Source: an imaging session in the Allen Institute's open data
# Familiar pictures set the standing level of inhibitory activity in mouse visual cortex

A picture flashed for a quarter of a second might be expected to recruit a brief pulse of inhibition and leave little behind. In the primary visual cortex (V1) of this trained mouse, the pulse was only part of the response. As a picture repeated, the inhibitory cells settled over several seconds to a standing level of activity that depended on which picture it was. With the same grey screen in front of the animal between flashes, that level ranged from 13% to 27% above baseline in one large group of cells.

The animal's own actions moved the level as well. Nearly all the cells dropped when the mouse stopped to lick. In one long pause, most stayed low for over a minute while a small group in upper layer 2/3 climbed from 16% to 68% above baseline.

## The circuit and the experiment

Cortical inhibition is divided among several families of neurons. From other work, parvalbumin (PV) cells mainly inhibit the cell bodies of excitatory neurons, and somatostatin (SST) cells their dendrites. VIP cells mainly inhibit other inhibitory cells, especially SST cells, which inhibit them in return. Layer 1 holds further types, including neurogliaform cells. These families differ in how they follow both vision and behavioural state (Bugeon et al., 2022, PMC9279161).

Here the calcium indicator jGCaMP8s was targeted to inhibitory neurons as a whole, in one adult male mouse. The families cannot be told apart in this recording, so any family name given to a group below is a guess. Eight planes, 46 to 296 µm deep and 400 µm wide, were imaged about 11 times a second. They yielded 423 cells, leaving out duplicates and cells near the field's drifting edge. Activity is given as percent fluorescence above a cell's baseline (ΔF/F), and differences as points on that scale.

The mouse was at the last stage of training on a change-detection task. One of eight familiar natural pictures appeared for 250 ms, followed by 500 ms of grey, over and over. About every ten seconds the picture changed, and a lick 150 to 750 ms later earned water. No flashes were omitted. Five minutes of blank screen came before and after the hour-long task, and ten repeats of a 30-second film ended the session.

This mouse was a persistent runner, moving for 85% of the task. It answered promptly at first, then increasingly late. For the last 14 minutes it all but gave up licking and ran much faster.

## Inhibition follows the pictures on two timescales

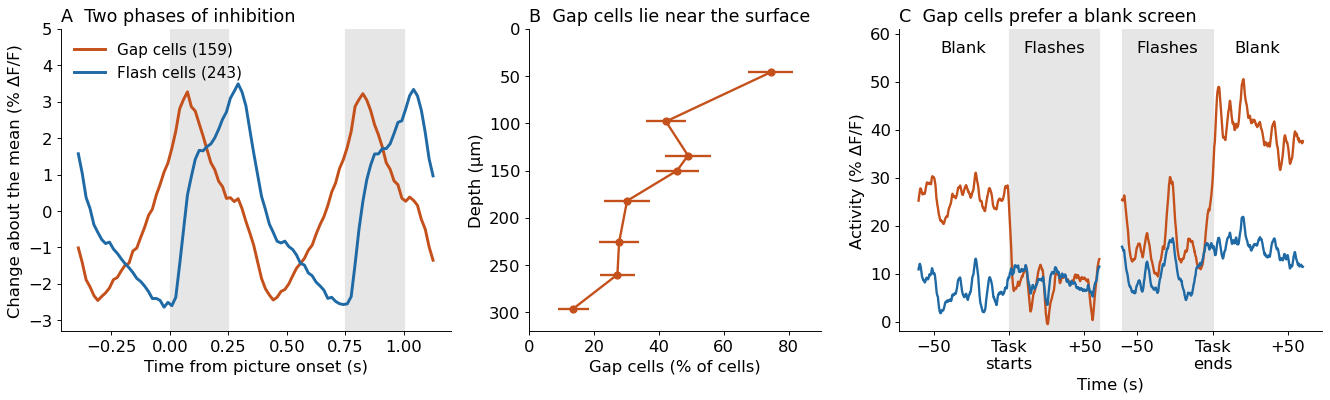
**1. Superficial cells tend to rise in the gaps, and deeper cells with the picture.** Of the 423 cells, 159 (38%) climbed during the grey interval. These "gap cells" began rising about 300 ms before each flash, peaked 75 ms after it began, and then fell. Another 243 (57%), the "flash cells", began rising about 40 ms after picture onset and peaked at 290 ms. The two groups are parts of a continuum, but a cell's place on it was stable between the two halves of the task (r = 0.92). Gap cells made up 74% of cells at 46 µm, in layer 1, 45% at 98 to 150 µm and 14% at 296 µm.

Some of the flash signal comes from the neuropil, the mesh of labelled fibres around each cell. Subtracting it in full left 186 of the flash cells and all the gap cells.

The climb looks like anticipation, but it did not depend on the mouse trying. It measured 2.1 points early in the task and 2.2 after the mouse had quit. Most gap cells also preferred having no pictures at all. The group's activity fell from 26% to 8% across the start of the task, and rose from 17% to 40% across its end. The mouse slowed at both transitions, so speed cannot explain the opposite signs. Over each whole blank period, gap cells were about 15% brighter than during the task.

VIP cells are known to ramp between familiar pictures and to be suppressed by them (Garrett et al., 2020, PMC7043888). Many gap cells are probably VIP cells, though their abundance in layer 1 suggests that other families do the same. The simplest mechanism is that each flash recruits inhibition onto these cells, and the ramp is their recovery from it.

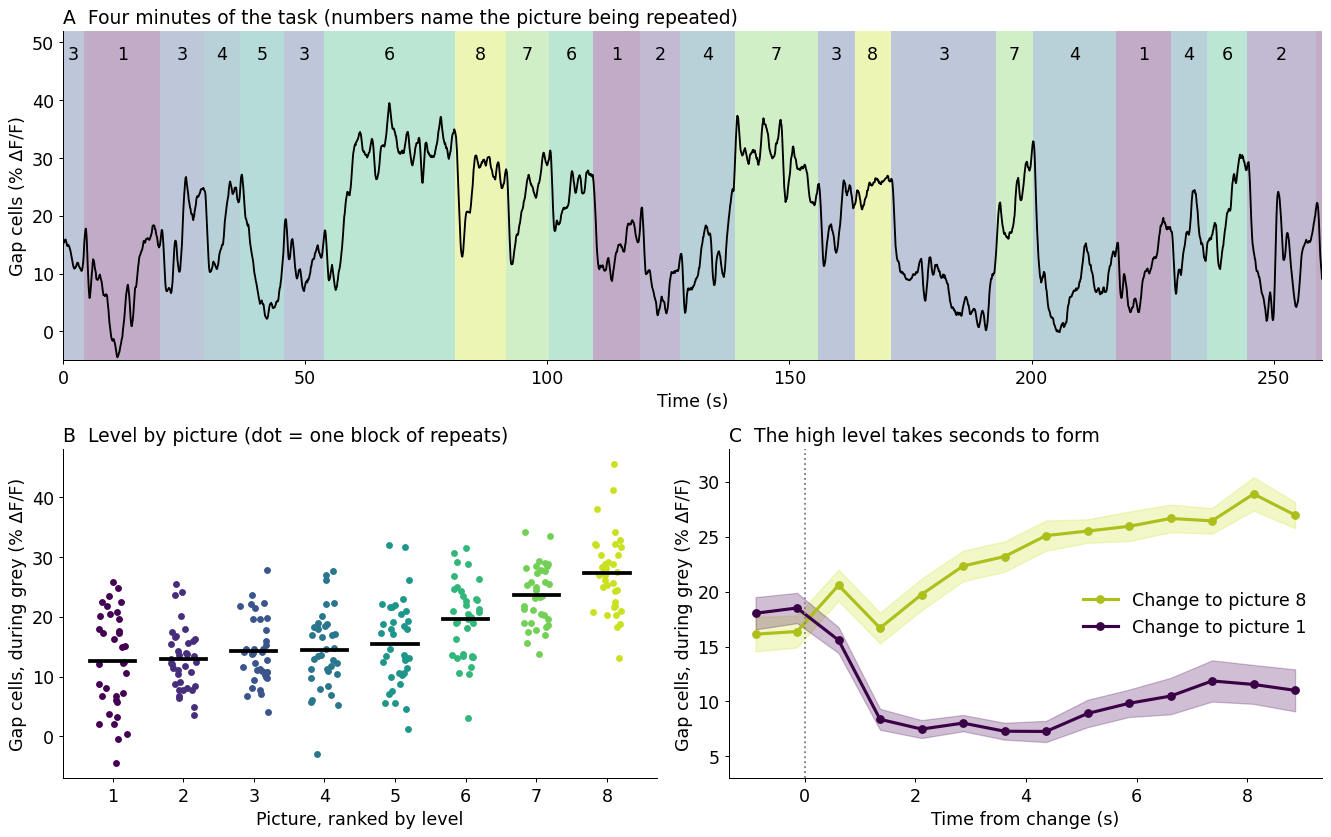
**2. The repeated picture sets the population's level.** Once a picture had repeated six times, gap-cell activity late in the grey interval ranged from 12.6% for the lowest picture to 27.3% for the highest. Three pictures stood out, while the lowest five gave much the same level. The spread exceeds the 5.7-point ripple made by the flashes themselves, but calcium smooths fast changes. In estimates of firing, it was about 70% of the ripple. The profile across pictures was similar in the two halves of the task (r = 0.87). Picture identity affected the level in 414 of the 423 cells, beyond what shifted picture sequences gave.

The surprise is that the two groups agreed. If flash cells simply suppressed gap cells, a picture that raised one should lower the other. Instead, flash cells ranged from 4.6% to 13.8% in nearly the same order (r = 0.95 across the eight pictures). Cells still had preferences of their own, and one in six leaned against the common order. The pattern across cells during a single grey interval identified the picture with 99.9% accuracy in held-out stretches of the task, against 12.5% by chance. Lingering calcium could contribute much of that accuracy.

Running does not account for the levels. At matched speeds, the two extreme pictures gave 14.5% and 29.6% in gap cells. Picture identity and slow drift together explained 43% of the variation between blocks of repeats, against 27% for running, licking and drift. Nor is the effect borrowed from the neuropil, since nine tenths of it survived full subtraction. It shrank but persisted after the mouse quit, at 15% versus 23%.

The level may be linked to behaviour. Before it began to give up, the mouse failed to lick for 27 of 68 changes to three of the pictures, but for only 2 of 107 changes to the other five. The three neglected pictures included the two with the highest levels. With only eight pictures the relation is merely suggestive (r = 0.68, p = 0.07).

My guess is that the pictures differ in how strongly they engage lasting suppression in this patch of cortex. A picture with little contrast in this part of the visual field would let cells drift toward their blank-screen state. Contrast is known to affect VIP and SST cells in complementary ways (Millman et al., 2020, PMC7591255). A picture-specific change in arousal or pupil size could also do it. Neither the pictures nor the pupil could be examined.

**3. The level takes several flashes to form.** Allowing for running and licking, gap cells expressed 14% of the new picture's effect after its first flash, 48% after the third and 87% after the sixth, some 4.4 seconds in. The old picture's effect faded with a time constant of about 1.4 seconds. The quick early fall for the lowest picture in the figure also includes the lick-related drop described below.

Slow calcium clearance could mimic such a build-up by stacking one response on the next. Two observations argue that this is not all of it. A picture's level was unrelated to the size of the jump each flash evoked (r = 0.01 in gap cells, 0.15 in flash cells). And the neuropil lost about four fifths of the old level within one flash, yet needed three flashes to get halfway to the new one. However, estimates of firing that discount calcium decay built up faster, and lost the old picture within a flash or two. The lingering trace of the previous picture therefore should not be called a memory.

Slow adaptation in the network may supply the rest of the build-up. PV and VIP cells in V1 are known to grow more active over seconds of sustained stimulation, while most SST cells decline (Heintz et al., 2022, PMC8873261).

## Inhibitory cells drop when the mouse answers

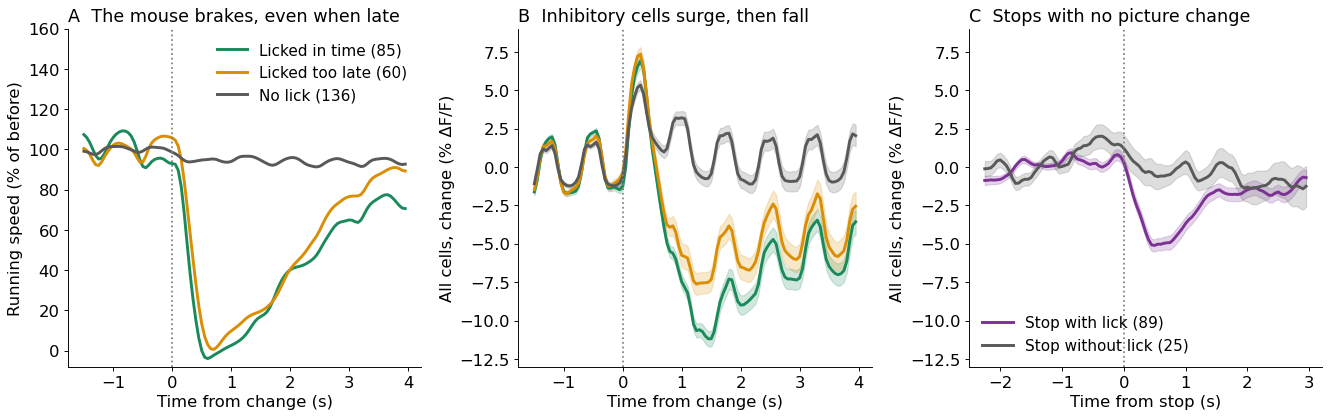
**4. Many apparent misses were late detections, and the cells signalled even unanswered changes.** The task scored 85 hits and 199 misses. Yet on 60 changes the mouse licked just too late, at a median of 0.96 seconds against 0.43 on hits. Its legs were hardly late at all. Running speed had halved by 0.32 seconds on these trials and by 0.28 seconds on hits. The mouse had seen the change, and it was mainly the lick that had slowed.

A change roughly doubled the flash cells' response, from 4.7 points for a repeat of the same picture to 9.1. In all, 289 gap and flash cells responded significantly more to changes, and 11 less. The flash cells' response was 10.0 points on hits and 10.0 on late answers. On the 136 changes that drew no lick it was 8.1, a difference that survived allowing for which pictures were shown. Those trials came mostly late, when responses to repeats had also shrunk, and allowing for time in the session halved the shortfall.

The change signal thus remained largely intact while the score collapsed. It probably arises because a new picture arrives through inputs that have not yet adapted. My guess is that the lick slowed for reasons beyond V1, perhaps as thirst waned.

**5. Stopping to lick lowers activity in nearly every inhibitory cell.** Between 1.1 and 1.85 seconds after a rewarded change, mean activity had fallen by 9.7 points from a starting level of 15.5%. The fall was significant in 376 cells, and only 7 rose. Recovery was still incomplete four seconds after the change.

Water was not required. Late, unrewarded answers produced a fall of 6.3 points, in much the same cells (r = 0.84). The picture change was not sufficient, because activity after unanswered changes did not fall on average. It was not necessary either: 89 stops with a lick but no change gave a fall of 4.2 points.

The 25 stops without a lick gave a smaller fall, 0.3 points, or up to about 2 depending on how a stop is measured. These came mostly late and began from a lower level, but they suggest that halting the legs is not the whole cause. Running still mattered: with no lick nearby, activity was about 5 points lower at rest than in a steady run. Brain movement is an unlikely explanation, as it should brighten a cell in one plane while dimming it in the next. Of 44 cells seen in two planes 16 µm apart, 43 dimmed in both after hits.

Locomotion is known to raise the activity of several inhibitory families (Dipoppa et al., 2018, PMC5946730). The probable mechanism is a brief withdrawal of that drive, perhaps cholinergic, as the mouse switches from running to licking. Reward has been reported to activate most VIP cells across cortex during early learning (Szadai et al., 2022, PMC9683790). Nothing so widespread appeared in this practised runner, although the fall could have hidden a smaller reward signal.

## One long pause revealed a different circuit state

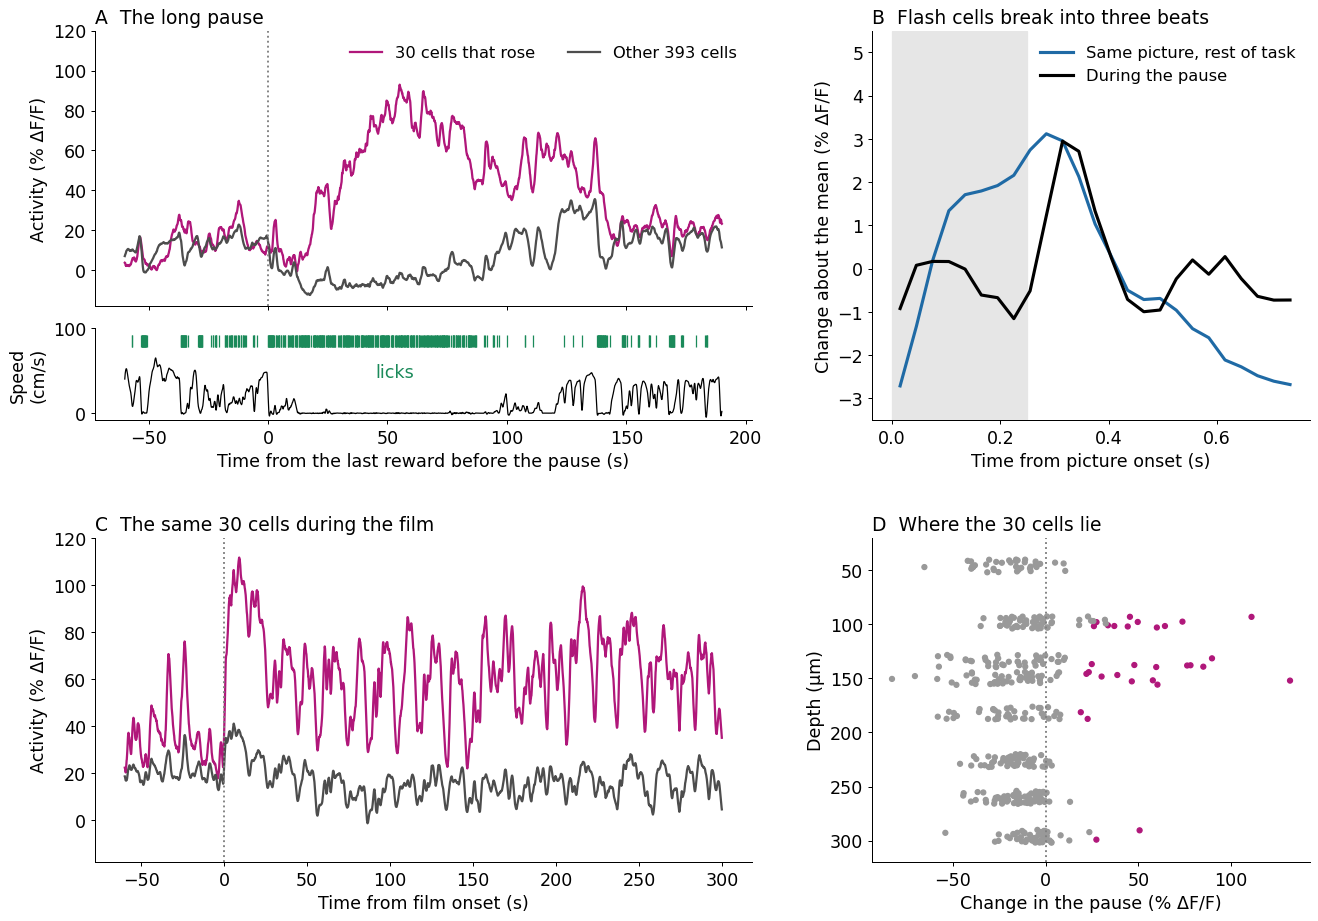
**6. When most cells went quiet, thirty did the opposite.** Half an hour into the task, the mouse took a reward and soon afterwards stopped running for about 85 seconds. The lick sensor registered 328 contacts in a minute and a half with no further water. They lacked the steady rhythm of drinking and the disc jiggled throughout, so the mouse may have been grooming or pawing the spout. Because contacts postpone the next change, one picture kept repeating. This happened only once.

Activity fell in 82% of cells, and the flash response changed shape. Flash cells normally rise and stay up while the picture is on. Now that sustained rise was almost absent, at 0.2 points against 4.7 for the same picture at other times. In its place came three beats, near 0.08, 0.32 and 0.6 seconds, the largest just after the picture vanished. Power at 3 to 5 Hz in the neuropil tripled, peaking at 4 Hz, a multiple of the flash rate.

Other long blocks, though none nearly this long, kept a normal response of 4.8 points. The beats followed the flashes, whereas the spout contacts did not. The first two could be plain responses to onset and offset, but the third came with nothing happening on the screen. It resembles the roughly 5 Hz ringing that familiar stimuli can evoke in mouse V1 (Gao et al., 2021, PMC8018737). The cortex may have slipped into a more oscillatory state, but arousal was not measured, and grooming could also have changed what reached the eye.

Meanwhile 30 cells rose by more than their usual range of fluctuation (one standard deviation), from 16% to 68% on average. They began about 20 seconds after the reward and peaked near 55 seconds. In 98 other one-minute windows, the median number of cells passing this criterion was one and the maximum 25. Twenty-six of the 30 lay 98 to 150 µm deep, a band holding 40% of all cells. None was in the layer 1 plane.

These were not simply cells that prefer stillness. In the film, half an hour later, 29 of the 30 again exceeded their task level, averaging 63%. They averaged 61% even while the mouse ran. Their median gain in the film was 48 points, against 2 for other cells at the same depths. The film played no part in choosing them, which makes this independent evidence of a real group.

Their depth would fit a subtype of VIP cell or a related family. VIP cells are driven by novel pictures and suppressed by familiar ones (Garrett et al., 2020). My guess is that these cells are held down by the ordinary routine of familiar flashes, and escape when either the input or the cortical state departs from it.

## What the cells share without a stimulus

**7. Cells keep their partners when the pictures stop.** With the effects of pictures and measured behaviour set aside, pairs of cells still fluctuated together. Their mean correlation was 0.13 in the task and 0.10 on the blank screen. The pairs that were most coupled in the task were also most coupled on the blank screen (r = 0.61 across pairs, near zero with cells shuffled). The two blank periods, an hour apart, agreed about as well (0.60). Blank-screen coupling said much less about whether two cells liked the same pictures (0.25) or the same moments of the film (0.21).

Coupling declined gently with separation. Within a plane it fell from 0.19 for cells 15 to 40 µm apart to about 0.14 beyond 250 µm. For cells nearly above one another, it fell from 0.18 between nearby planes to 0.10 between planes at least 170 µm apart. Full neuropil subtraction lowered the task mean to 0.08 but kept the trends with distance and depth, and the match between task and blank screen.

Two opposite sets stood out at the start and end of the task. One set of 140 cells, three quarters of them no deeper than 150 µm, was clearly more active on the blank screen both times. These cells fluctuated as a team in the task, with a mean correlation of 0.26. Another 45, typically deeper, depended on the pictures, averaging 16% in the task and about zero without it. They behave as SST cells might, and did not share the common ranking of pictures.

Mutual inhibition would predict a seesaw between the two sets. Correlations between their cells averaged only −0.02 in the task and +0.05 on the blank screen. With the neuropil fully subtracted, which may overcorrect, the two sets' averages did move oppositely, in the task only (r = −0.36). A weak seesaw could lie hidden under the shared fluctuations.

Stable coupling of this kind probably reflects common input and cell family. Arousal that the running disc does not capture could supply part of it.

## What this suggests about the circuit

In this one mouse, inhibitory cells took turns within each flash cycle but mostly moved together over seconds. They rose together for certain pictures and fell together when the animal answered. Those slow shifts rivalled the response to an ordinary flash. Each new picture therefore met an inhibitory network whose state was set by the previous few seconds of seeing and acting. Excitatory cells were not recorded, and some inhibitory cells inhibit each other, so whether a high level means a more suppressed cortex remains open.

